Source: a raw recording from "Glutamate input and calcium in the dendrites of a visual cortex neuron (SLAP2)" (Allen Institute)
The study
The project records signals in the dendrites of single neurons in mouse primary visual cortex. In this session a male mouse (828408, genotype wt/wt, about 17 weeks old) was shown visual sequences containing rare mismatches.

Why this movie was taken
It is one short stretch of a longer session, not chosen for what it shows, and it may be uneventful. A second excerpt, window2.avi (segment 101), shows the same dendrites. Green is the glutamate sensor iGluSnFR4f (brighter when glutamate near the membrane rises); magenta is the calcium sensor RCaMP3 (brighter when calcium rises). The colour assignment follows the channel order in the metadata. The SLAP2 two-photon microscope scans only chosen patches around dendrites; black is unscanned, so patch outlines are not anatomy. There is one panel with both colours overlaid, at 0.25 µm per pixel (about 130 by 158 µm), with 160 frames from 0 to 7.95 s, 0.05 s apart. Motion-corrected 80 Hz frames were averaged in fours, blurred by 1.3 pixels and shown at one fixed contrast (gamma 0.7 green, 0.9 magenta), so very brief or faint events may be softened. Stimulus times are not included; no change can be tied to a particular image.

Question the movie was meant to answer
Do the glutamate and calcium signals change during these 8 s, in which patches and when, and do the two colours change together or separately?

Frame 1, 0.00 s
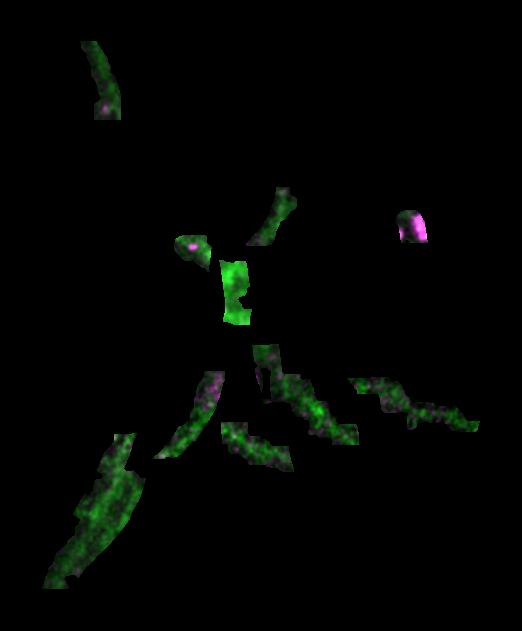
The system is the dendritic arbor of a neuron in mouse primary visual cortex, sampled as separate patches on branches that seem to converge on a thick central segment, probably the soma or a proximal dendrite. Presynaptic axons release glutamate onto spines and shafts; iGluSnFR4f in the membrane reports that release within milliseconds, and it clears quickly by diffusion and uptake. Glutamate opens AMPA and NMDA receptors, and calcium enters through NMDA receptors and voltage-gated channels, the latter also opened by back-propagating spikes. RCaMP3 reports this more slowly. Local input could therefore raise glutamate without much calcium, whereas spiking could raise calcium across branches without matching local glutamate.

At this moment the arbor shows no sign of widespread calcium entry: RCaMP3 is dim and speckled along most branches. It is intense only in one small isolated patch and at a compact spot beside the central segment, which could be active structures, another cell's process, or steady bright deposits of sensor. iGluSnFR4f is brightest in the central segment, which may simply hold more sensor-bearing membrane; the branches show a faint, grainy baseline. One frame cannot separate resting fluorescence from activity, so the coming changes within each patch are the test.

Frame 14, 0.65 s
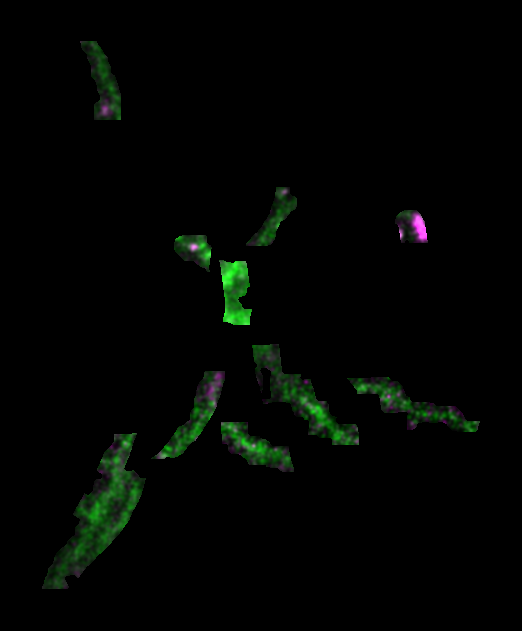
The neuron stays near baseline over most of this interval, with no calcium rise spreading through the arbor. A burst of spikes would be expected to lift RCaMP3 in several branches together and then decay over hundreds of milliseconds; RCaMP3 is about 9–18% higher in several patches at 0.25 s, but only for a single frame. Single spikes or sparse release could still be lost in the noise and averaging.

The one glutamate candidate is the tip of the shorter upper branch, where iGluSnFR4f rises by about 30%, 60% and 25% in three successive frames centred on 0.50 s, then returns to baseline. RCaMP3 in the bright spot at that tip changes by no more than its noise. Brief release would look like this, but so could a slight shift at the patch edge.

The central segment holds the same high iGluSnFR4f throughout, although synaptic glutamate clears within milliseconds, so abundant sensor membrane now looks likelier than ongoing release. The isolated patch and the compact spot beside the central segment keep their RCaMP3 signal without clear decay, favouring steady sensor accumulation or persistently high calcium, though much of the isolated patch is beyond the display range and a further rise there could be hidden. The branch below the central segment keeps a brighter iGluSnFR4f stretch midway along it, with flickering grains.

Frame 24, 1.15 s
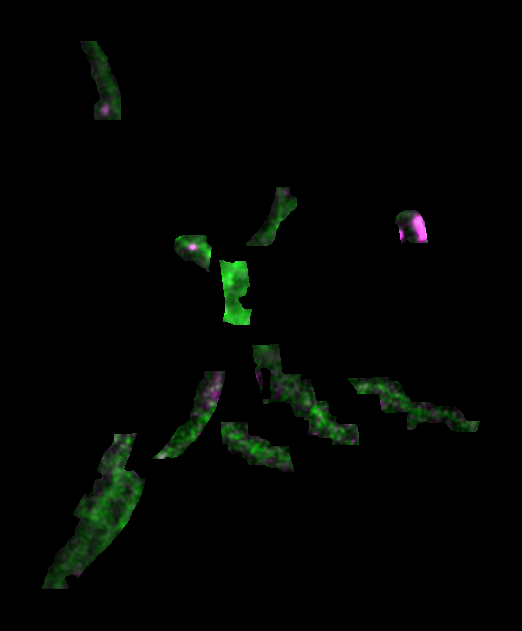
The rightmost branch may be receiving a brief glutamate input. At 0.95 s both sensors brighten by about 40% at its near end, and iGluSnFR4f along the whole branch is 17–21% higher at 0.95 and 1.00 s before subsiding; the near-end spot is back to its usual level by 1.15 s. Release with local calcium entry could do this. However, the central segment and several lower patches also gain about 8% iGluSnFR4f in these frames, and RCaMP3 rises without the lag expected of it, so slight movement or noise remains a strong rival.

No calcium rise is shared across branches. iGluSnFR4f brightens beside the compact RCaMP3 spot and at the upper end of the large distal patch near 0.90 s, the latter by about 20% for two frames. The compact spot itself dims and recovers irregularly, without the quick rise and slower decay expected of a calcium transient.

One branch below the central segment has a stable difference along its length: its end nearer that segment keeps more RCaMP3 signal, while iGluSnFR4f is stronger farther out. RCaMP3 fills the cytoplasm whereas iGluSnFR4f sits on the membrane, so this probably reflects local differences in sensor content, dendrite volume or resting calcium, or a neighbouring process overlapping the branch. Separate signals here are therefore not evidence of separate activity.

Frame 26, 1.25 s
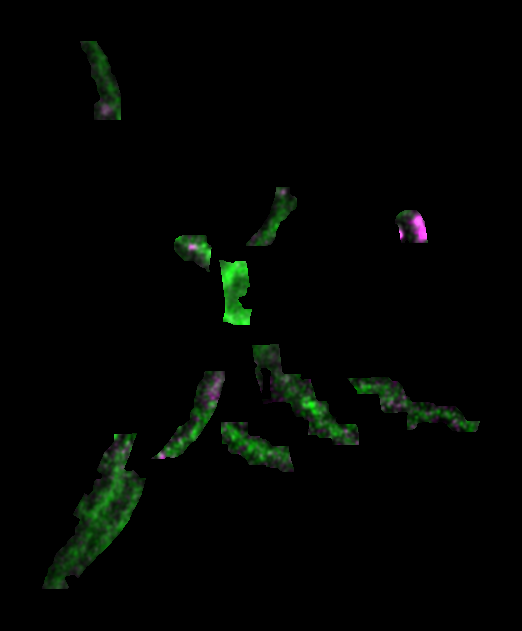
The neuron still shows no coordinated response: RCaMP3 does not rise together across its branches, so there is no evidence of a spike burst invading the arbor during this tenth of a second.

The one local candidate is the far tip of the branch that carries more RCaMP3 at its other end. Both sensors are moderately bright there at first, then RCaMP3 stands out at 1.25 s. Calcium entering a spine or short dendritic stretch after glutamate release could give that order, but the rise occupies a single frame at a patch edge, where noise or slight tissue movement could also produce it. A real transient should persist over the next few frames, because calcium and RCaMP3 recover more slowly than glutamate.

iGluSnFR4f also brightens slightly in the known stretch midway along the neighbouring branch, but within its usual flicker. The compact RCaMP3 spots dim a little, again without a clear decay.

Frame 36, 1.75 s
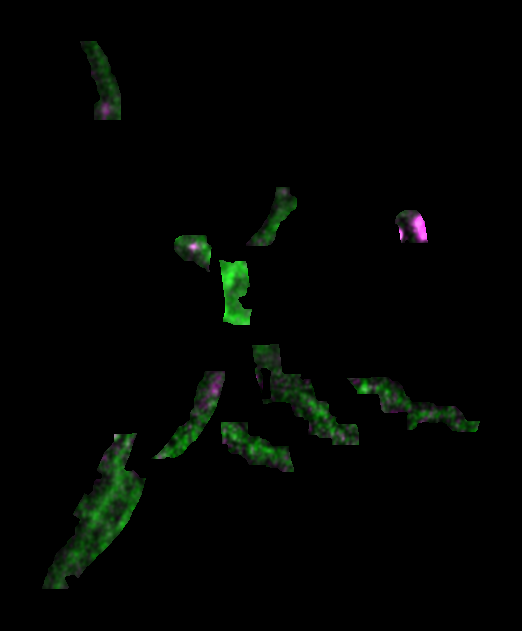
The neuron still shows no spike-like response: RCaMP3 does not rise across its branches together, and the isolated patch and central segment hold steady.

The candidate at the far branch tip is now weaker. Its RCaMP3 signal is still raised at 1.30 s but no longer stands out by 1.35 s, and the tip dims by 1.75 s. A calcium transient should have faded progressively as pumps and buffers cleared calcium and RCaMP3 released it, so noise or slight movement at the patch edge is likelier, though a small event cannot be excluded.

The iGluSnFR4f-rich stretch midway along the neighbouring branch is strongest at 1.25–1.35 s and about a third weaker by 1.75 s, most of that lost in the last frame. A fall below its usual level is not what clearance of one release would leave behind, so a brief focus shift or chance is likelier than fewer small inputs. RCaMP3 dips there only within its noise, so nothing indicates that glutamate and calcium are coupled.

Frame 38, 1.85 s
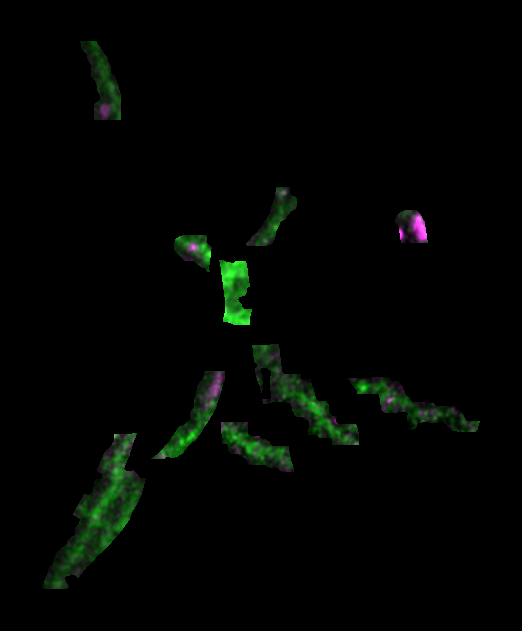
Several stretches of the arbor may be receiving slightly more glutamate by 1.85 s. iGluSnFR4f is 7–12% brighter in the central segment, the compact-spot patch, the short lower branch and the uppermost branch, and almost 30% brighter in the outer half of the branch whose near end is rich in RCaMP3. The stretch midway along the neighbouring branch spreads into a longer band without getting brighter overall. Many axons releasing together, as cortical inputs can, would raise several patches at once.

RCaMP3 is also higher in most patches in the same frame, by up to about 10%. Calcium entry should be reported later than glutamate, so a simultaneous rise in both sensors points rather to a small movement of the tissue in depth; the isolated patch, which loses iGluSnFR4f at the same moment, fits that. RCaMP3 stands out locally in a small spot at the bend of the rightmost branch and a speck at a patch edge. Only persistence would make these credible as local calcium entry.

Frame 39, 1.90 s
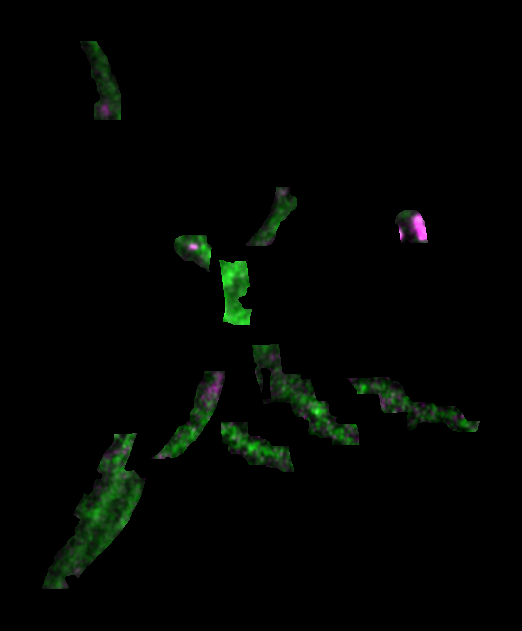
The slight, scattered iGluSnFR4f rise has mostly subsided within one frame: the central segment and the outer half of the RCaMP3-rich branch are dimmer again. Glutamate cleared by diffusion and uptake could fall this quickly, but so could noise or a brief focus shift, so a shared volley of input remains unproven.

The exception is the stretch midway along the neighbouring branch, where the longer band gives way to one compact bright spot a few micrometres across. Release onto one spine or a small cluster would probably look like this, and the site has brightened repeatedly, though its usual flicker is a rival explanation. RCaMP3 does not rise there, so any input has not produced detectable calcium entry yet.

The RCaMP3 spot at the rightmost branch's bend fades and the edge speck is gone, too fast for a typical calcium transient. The compact spot brightens within its irregular range, and no arbor-wide calcium rise follows.

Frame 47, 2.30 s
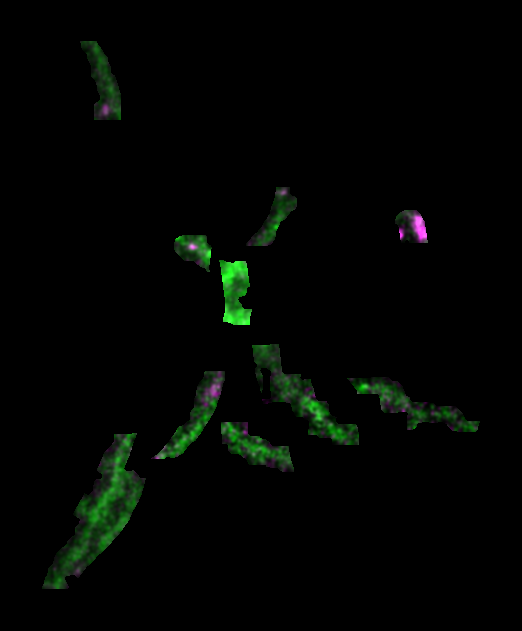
The neuron again shows no sustained calcium rise across the arbor. The slight iGluSnFR4f increase near 1.85 s has therefore gone about 0.4 s without a spike-like RCaMP3 response, so lag is now a weak explanation for its absence.

At 2.30 s much of the arbor brightens together instead: iGluSnFR4f is 7–15% higher in seven of the ten patches, including the central segment and the large distal patch, and RCaMP3 is 4–11% higher in most of them in the same frame. Shared input would raise iGluSnFR4f this way, but RCaMP3 rising with no delay fits a small shift in depth better.

The site midway along the branch below the central segment weakens at 1.95 s, brightens again at 2.05 s, then breaks into shifting grains. At 2.05 s it turns paler, as if RCaMP3 rose with iGluSnFR4f, but this is lost by 2.10 s, too soon for a typical calcium transient. At the rightmost branch's bend RCaMP3 is about 40% higher at 2.00 s without matching iGluSnFR4f, then falls back at once. The neighbouring branch's RCaMP3-rich end strengthens and weakens several times without a rise-and-decay course, probably flicker around a steady difference.

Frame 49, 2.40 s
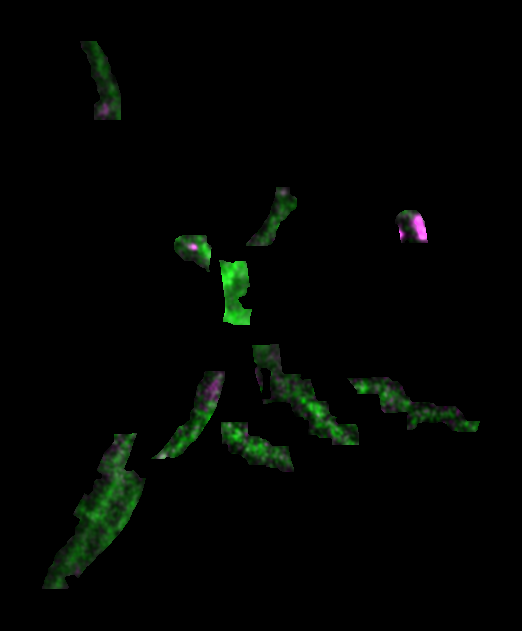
The neuron returns to baseline: the rise shared by many patches at 2.30 s is gone by 2.35 s in both sensors. iGluSnFR4f falls within tens of milliseconds of a release, with a decay constant near 26 ms in cortical axons (PMC12904790), so its drop alone does not exclude shared input. RCaMP3 falling just as fast does argue against calcium entry, because calcium and its sensor recover over hundreds of milliseconds, so a small focus shift is the likelier cause.

The near end of the rightmost branch keeps a compact iGluSnFR4f spot in all three frames. Glutamate from a single release clears within milliseconds, so this is probably a sensor-rich spine or stretch of membrane, though repeated release could also sustain it. RCaMP3 does not build up there.

The far tip of the RCaMP3-rich branch looks pale at 2.40 s, but RCaMP3 there is no higher than usual and iGluSnFR4f varies within its noise. This is therefore a tip that is bright in both sensors at the patch edge, not a new calcium rise. The short lower branch gains a little iGluSnFR4f, within its flicker.

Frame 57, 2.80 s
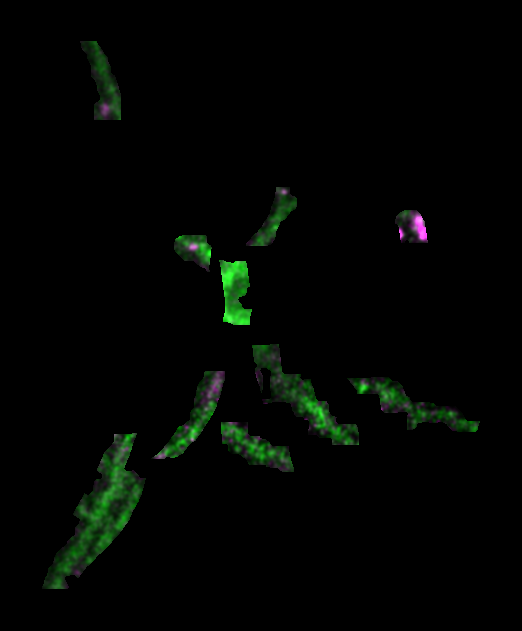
Much of the arbor brightens by 2.80 s, the broadest change so far. From 2.75 s iGluSnFR4f rises in most patches, and at 2.80 s it is 10–18% above its usual level in the large distal patch, the RCaMP3-rich branch, both upper branches and the compact-spot patch, and 7% above in the central segment. A volley from many axons could do this. RCaMP3 rises too, by about 10–18% in five patches, but in the same frames rather than later, and the isolated patch loses about 6% of its RCaMP3 at 2.80 s. Opposite changes in structures at different depths suggest that the tissue moved slightly through the focal plane, though some real shared input could be mixed in.

Smaller rises come first. At 2.45 s iGluSnFR4f is 10–16% higher in five patches, and at 2.50 s the short lower branch reaches about 20% above its usual level before falling back by 2.60 s. RCaMP3 does not build up after either.

The far tip of the RCaMP3-rich branch brightens in RCaMP3 by about a third at 2.60 s, then varies within its noise, without a clean rise and decay. In the isolated patch iGluSnFR4f dips by about a fifth at 2.70 s before RCaMP3 narrows, which also fits movement rather than falling calcium.

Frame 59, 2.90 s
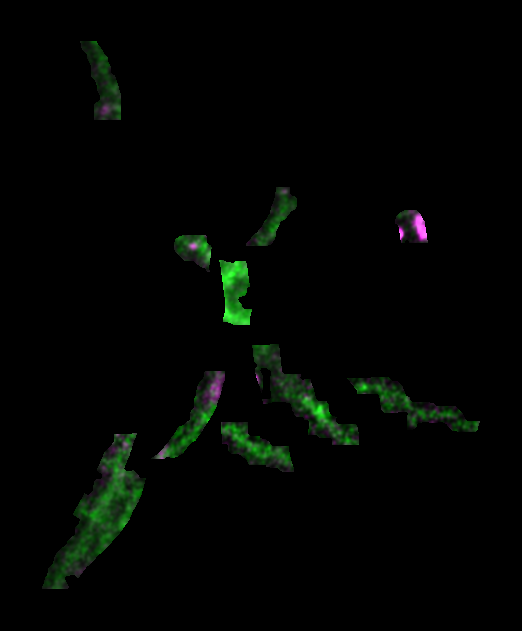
The shared brightening peaks and fades. At 2.85 s iGluSnFR4f is still 10–15% high in the large distal patch, the branch with the iGluSnFR4f-rich stretch, the RCaMP3-rich branch and two upper patches; by 2.90 s most patches are within 10% of baseline. RCaMP3 stays about 10% high in three of the lower patches at 2.90 s, one frame longer. Calcium entry could trail glutamate like this, but the lag is only a frame and other branches do not join, so a small depth movement remains likelier than a spike burst.

The iGluSnFR4f-rich stretch midway along its branch gathers into a compact spot at 2.85 s, then is brightest slightly farther out at 2.90 s, almost 80% above that site's usual level. This exceeds the shared rise, so release at a synapse there is credible, though shifting grains over sensor-rich membrane look much the same. RCaMP3 rises there only within its noise.

RCaMP3 strengthens in the near end of the neighbouring branch, by about 13% and then 20%. iGluSnFR4f rises with it at 2.85 s and is back to its usual level at 2.90 s. This end has fluctuated before, so only a further rise and slow decay would make calcium entry convincing.

The isolated patch's bright RCaMP3 area remains slightly dimmer than usual in both frames.

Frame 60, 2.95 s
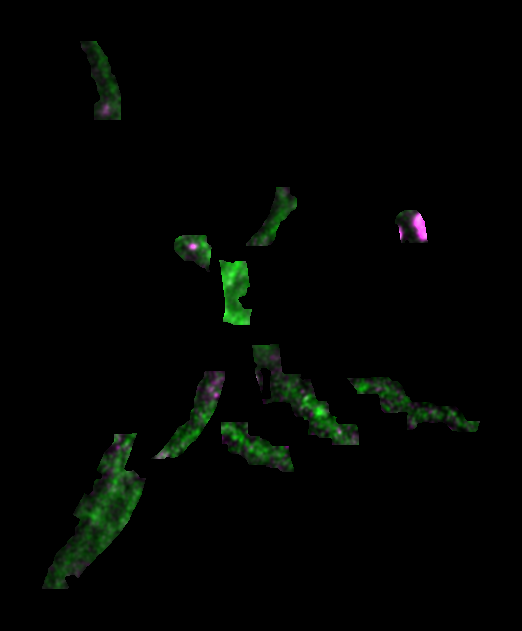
The arbor drops below baseline at 2.95 s: iGluSnFR4f is 13–16% low in the central segment and the rightmost branch and 5–8% low in most other patches. Clearance of released glutamate would return the sensor to baseline, not below it, so this undershoot supports tissue movement as the main cause of the preceding shared rise.

The possible calcium rise in the near end of the RCaMP3-rich branch does not develop. RCaMP3 there drops within one frame from a continuous band to weaker patches with one small spot. Calcium clearance and RCaMP3 would normally decay more slowly, so the increase at 2.85–2.90 s was probably movement or flicker around that end's steady difference.

Along the neighbouring branch the iGluSnFR4f spot holds its position, still about 55% above that site's usual level while its surroundings dim, with a weaker spot closer to the central segment also staying in place. Because it goes against the shared fall, it is the best local glutamate candidate so far. A release near the end of one frame could carry into the next as the sensor decays, and renewed release at the same synapse would do the same; a sensor-rich spine is the rival. RCaMP3 does not rise at either spot. A paler speck near the branch's outer end is new and too brief to count as calcium entry.

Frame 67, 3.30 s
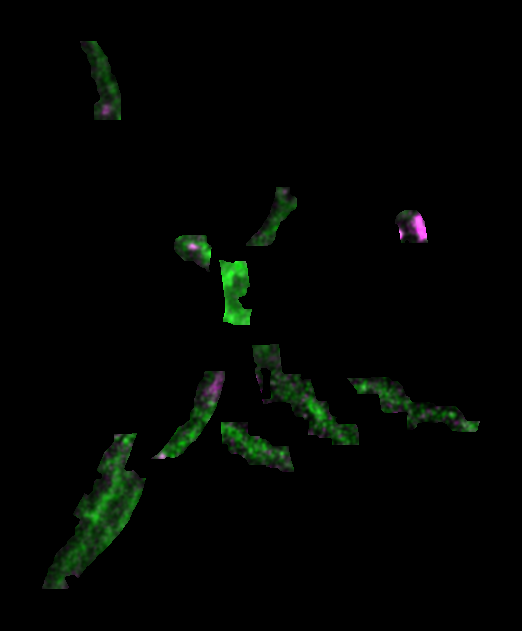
The outer end of the rightmost branch gives a sustained local glutamate candidate. iGluSnFR4f there is about 60–120% above its usual level from 3.10 to 3.30 s, strongest at 3.25 s, and RCaMP3 rises there at 3.25 and 3.30 s, later than iGluSnFR4f. Repeated release followed by calcium entry would give that order, since one release could not last five frames. The site lies at the end of a patch, however, where movement can also bring bright membrane into view, so the calcium reading depends on a slow decay.

The rest of the arbor recovers. iGluSnFR4f reaches its low point at 3.00 s, 12–19% down in five patches, and most patches are near baseline by 3.10 s, as expected when tissue returns to focus. RCaMP3 does not rise across branches, so there is still no sign of a spike burst.

The compact iGluSnFR4f spot midway along its branch is gone by 3.00 s and the weaker spot nearer the central segment is no longer distinct, which weakens my suggestion that they were fixed spines. The stretch regroups, most clearly at 3.25 s, without matching RCaMP3. In the large distal patch iGluSnFR4f strengthens along the axis from 3.20 to 3.30 s, by up to 9%. The RCaMP3-rich branch's far tip brightens at 3.00 s, weakens, then brightens again at 3.30 s, fitting movement at the patch edge better than one calcium transient.

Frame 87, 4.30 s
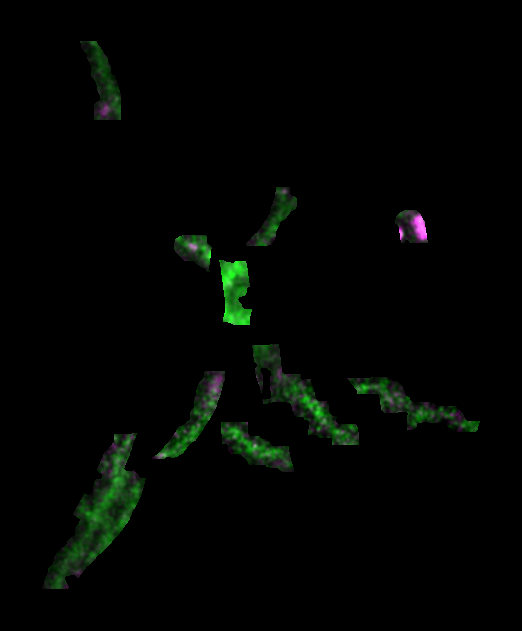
The neuron stays near baseline for another second. RCaMP3 does not rise across its branches together, so a sizeable spike burst, whose calcium signal should outlast several frames, is unlikely here.

The rightmost branch's outer end loses its signal at once: by 3.35 s RCaMP3 is back at its usual level and iGluSnFR4f nearly so. Glutamate could clear that quickly, but calcium would not normally do so, so release remains possible there while calcium entry is now doubtful.

The upper end of the large distal patch has a compact iGluSnFR4f spot at 3.45–3.50 s, about 20% above that end's usual level for two frames, which weakens by 3.65 s without an RCaMP3 rise that stands out from noise. Brief release there is possible but unproven. At 4.00 s iGluSnFR4f dips by about 6–11% in most patches and recovers, probably another small focus shift.

At 4.15 s the far tip of the RCaMP3-rich branch is brighter, but its near end and the compact spot are at their usual levels and RCaMP3 elsewhere tends to be low, so this is not a shared calcium signal. The axial strengthening seen at 3.30 s is less distinct by 4.30 s, and the stretch midway along its branch only flickers.

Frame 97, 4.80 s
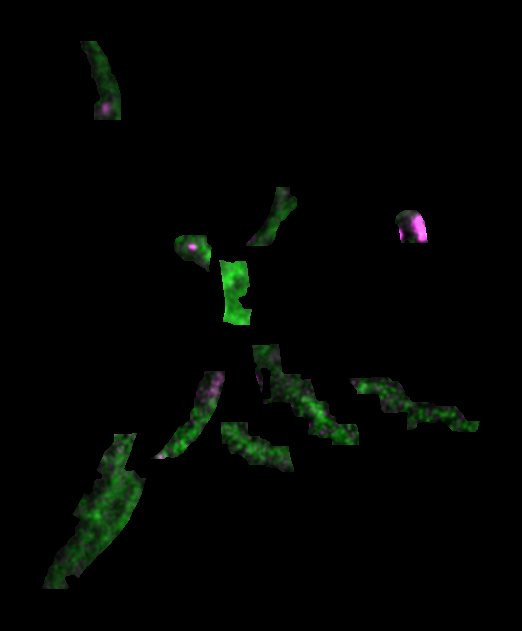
One synapse on the uppermost branch probably receives glutamate. A compact iGluSnFR4f spot about 1.5 µm across appears at 4.40 s near that branch's outer end, is 80–90% above the site's usual level in two successive frames, and fades to about 20% by 4.50 s. The abrupt start, spine-like size and fast fall are what a single release or a short run of releases would give: the sensor decays with a time constant near 26 ms in cortical axons (PMC12904790), so a release near the end of one frame carries into the next. The rest of the branch does not move with it. RCaMP3 does not follow beyond its noise, so any calcium entry was small or confined to a spine too faint to see.

RCaMP3 does not rise across the branches together, so there is no sign of a spike burst. By 4.80 s it is sharper in the compact spot beside the central segment and in the spot at the lower end of the uppermost branch, while iGluSnFR4f in the central segment is about 9% lower and that in the isolated patch is higher. Opposite changes like these fit a small focus shift acting on compact structures; a slow decay in the next frames would favour calcium instead.

The iGluSnFR4f-rich stretch midway along its branch brightens by about 25% at 4.60 s, then loosens by 4.70 s without matching RCaMP3, repeating its usual flicker.

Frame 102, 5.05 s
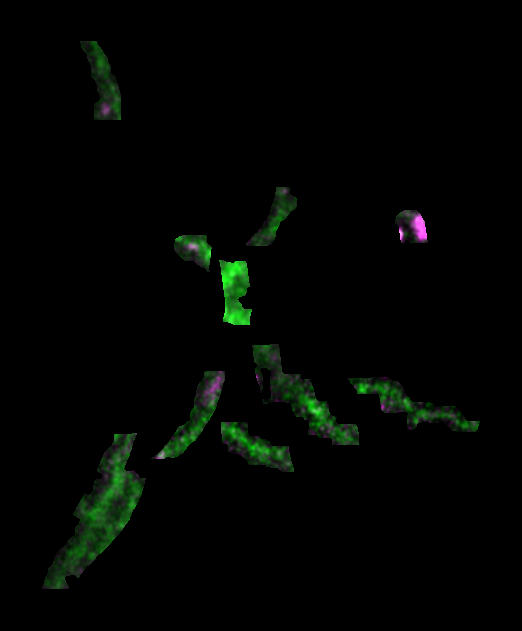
Most of the arbor dims and recovers together. At 4.85 s iGluSnFR4f is clearly low in the large distal patch, the compact-spot patch and the central segment and slightly low in most others, while it is almost 20% high in the isolated patch's bright area; by 4.95–5.05 s the arbor has recovered. Reciprocal changes between the arbor and a separate structure fit a small focus shift better than a change in glutamate.

The possible calcium rise in the small bright structures at 4.80 s does not decay as calcium should. RCaMP3 in the compact spot beside the central segment weakens by 4.95 s, partly recovers at 5.00 s, then turns paler and more spread out at 5.05 s. The spot on the uppermost branch is at its brightest at 4.85 s and back to its usual level one frame later. That is too quick for falling calcium, so focus or independent flicker is likelier.

RCaMP3 in the near end of the RCaMP3-rich branch stays within its earlier range. The iGluSnFR4f-rich stretch midway along the neighbouring branch elongates, then condenses at 5.05 s, and the short lower branch is also brighter at 4.95 and 5.05 s. Shared brief input could do this, but neither site shows a matching RCaMP3 rise and the changes resemble their usual flicker.

